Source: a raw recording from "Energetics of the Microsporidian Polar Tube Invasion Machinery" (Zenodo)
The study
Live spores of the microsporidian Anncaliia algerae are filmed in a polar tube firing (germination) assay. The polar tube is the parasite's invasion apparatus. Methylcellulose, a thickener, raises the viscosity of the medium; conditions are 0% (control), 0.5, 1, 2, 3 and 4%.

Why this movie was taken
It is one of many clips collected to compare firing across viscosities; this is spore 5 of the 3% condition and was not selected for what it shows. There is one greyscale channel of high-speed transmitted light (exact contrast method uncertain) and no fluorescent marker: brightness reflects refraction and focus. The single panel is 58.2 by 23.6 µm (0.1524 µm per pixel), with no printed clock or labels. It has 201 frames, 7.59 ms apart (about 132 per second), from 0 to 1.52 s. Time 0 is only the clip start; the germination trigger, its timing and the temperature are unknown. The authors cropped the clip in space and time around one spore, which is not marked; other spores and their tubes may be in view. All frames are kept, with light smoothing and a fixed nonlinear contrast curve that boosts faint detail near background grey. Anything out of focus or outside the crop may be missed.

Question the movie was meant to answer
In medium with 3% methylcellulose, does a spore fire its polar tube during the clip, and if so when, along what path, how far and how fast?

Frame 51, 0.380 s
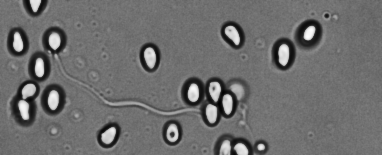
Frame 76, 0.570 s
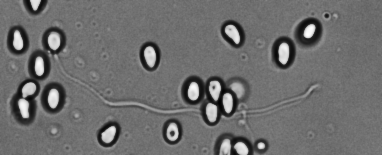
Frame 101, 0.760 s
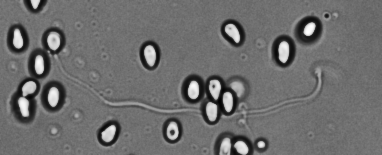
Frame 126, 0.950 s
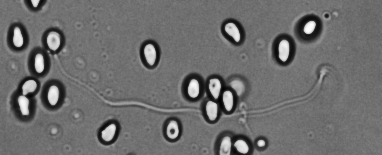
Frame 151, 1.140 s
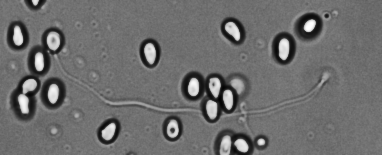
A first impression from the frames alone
Most of the spore's optical change comes after most visible tube growth. Seen: by about 0.57 s roughly 45 µm of tube is out, yet the grey interior patch has only just appeared. The patch keeps darkening and lengthening to about 1.15 s and beyond, while visible growth is slow or absent. If dimming reports contents leaving, most leave after the fast phase of elongation. Alternatives are water entering and diluting the contents, a swelling posterior vacuole replacing sporoplasm, or continued eversion out of focus. Elongation and emptying may therefore be separately timed steps. The defocused tip limits confidence.

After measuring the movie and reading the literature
Spore dimming overlaps tube growth, then continues
A microsporidian spore starts to lose optical contrast while its invasion tube is still shooting out and goes on dimming for about another second, but once the display curve is undone roughly half to two thirds of the dimming seen in the clip comes before the time when the first reader thought most of it began.

What cannot be tested comes first: this movie has no marker for contents, one focal plane and a processed brightness scale, so it cannot show when mass leaves the spore. It can show when optical contrast changes.

To infect a cell, a microsporidian spore turns a long tube inside out and drives its contents through it. The first reader saw the grey patch become obvious only with about 45 µm of tube out and suggested that most contents leave after fast growth.

The raw description is fair. The tube reaches 22.9 µm at frame 48 and 45.7 µm at frame 78, and the core dims to the end of the clip while five non-firing neighbours stay steady. 'Most' depends on how it is measured. The movie is displayed through a curve that flattens bright levels. I estimated its steepness from how camera noise shrinks with brightness and undid it. The core change done by 0.57 s goes from 40% to 54-68%, and the disc change from 33% to 50-64%; rim contrast is at 63% even as displayed. Dimming starts at about 0.27-0.30 s, with 9-14 µm of tube out, and the blurred tip signal spreads until 0.72-0.77 s. The steps overlap. Against this, the spore is still dimming when the clip ends: if the disc went on to background level, only about 26-37% would be done by 0.57 s.

Other movies are mixed. Two of five could be scored, giving three firing spores divided by neighbours. Loss during extension is clear in two and marginal in one. The core goes on falling after extension in all three. The whole disc does so in one, where most of its loss is late and a round droplet appears at the tube tip. That one event fits the reader's idea of late emptying.

The biology is largely established. In this species nuclei leave the spore about half a second after firing, just past half extension, and a static phase of about 0.8 s, thought to be cargo transit, comes before cargo emerges (PMC7526891). The source paper describes two-stage nuclear movement and proposes wall buckling or bubble formation as late drivers (PMC10942582). I found no brightness-against-length plot in the passages read; Frixione 1992 could not be opened.

The cause of dimming remains open: mass leaving, water entering, a swelling vacuole or a buckling wall could each lower contrast, and the patch starts in the half away from the tube exit. Cropping in time hides the end of dimming, and defocus hides the last part of the tube. Linear intensities, several focal planes and a nuclear dye would separate these.

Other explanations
1. 'Most change comes late' is partly a display effect: the asinh curve compresses bright levels, hiding early loss. For: undoing it moves the core share by frame 76 from 40% to 54-68%. Against: steepness is estimated, raw data were not available, and a longer clip would raise the late share. About 75% likely as the main reason for the headline.

2. Continued eversion out of focus. For: tip signal spreads to frames 96-102. Against: 14-25% of the core and 20-31% of the disc change comes after frame 110. About 70% as a contributor, not the whole.

3. The original reading, late emptying. For: slow tail in the main movie, late disc loss with droplet in 1 of 3 other spores, late core loss in 3 of 3. Against: large early share. About 40% that most dry mass leaves after fast growth; these data cannot settle it.

4. Posterior vacuole expansion, water entry, inward buckling or bubble formation makes the grey patch. For: it starts in the half away from the tube exit. No marker; about 35% as main cause of the patch.

5. Focus or lamp drift: excluded in the main movie; real in the 3% spore 3 and 4% movies, hence the neighbour correction.

6. Spore shift or tilt up to about frame 38 could add to early change; not tested.

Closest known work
Nearest: PMC7526891 (opened). A. algerae shows elongation (90% extension at 830 ms), a static phase (790 ms) hypothesised to be cargo transit, then cargo emergence; nuclei leave the spore about 500 ms after firing begins, just past 50% extension. Same: overlap of elongation and cargo exit, then transport after extension. Differs: nuclear dye rather than spore contrast. Left as new: only a label-free brightness-against-length curve for a few spores.

PMC10942582 (opened, source paper): two-stage cargo movement, buckled germinated spores; no brightness curve found.

PMC10931468 (opened): V. necatrix elongation, stasis during sporoplasm passage, refractory period. Different species.

PMC10381864 (opened): review of the three phases and vacuole swelling.

Frixione et al. 1992 on filament discharge and sporoplasm expulsion: seen only as a citation, not opened; may already describe this optical change.

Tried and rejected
My first draft treated the late fall in 3% spore 3 and the 4% right-edge spore as focus drift. Neighbour correction shows this holds for the 6-px disc (0.66 to 0.61 and 0.77 to 0.77 from frame 100 to the end) but not the core (0.47 to 0.09 and 0.77 to 0.55), so that was narrowed. 3% spore 3 has only one neighbour as control.

0% spore 7 was tracked but its contrast jumps with focus. The 3% spore 2 and 2% spore 3 movies were only viewed. No test could be run on raw linear intensities, several focal planes, dry mass or a cargo marker.

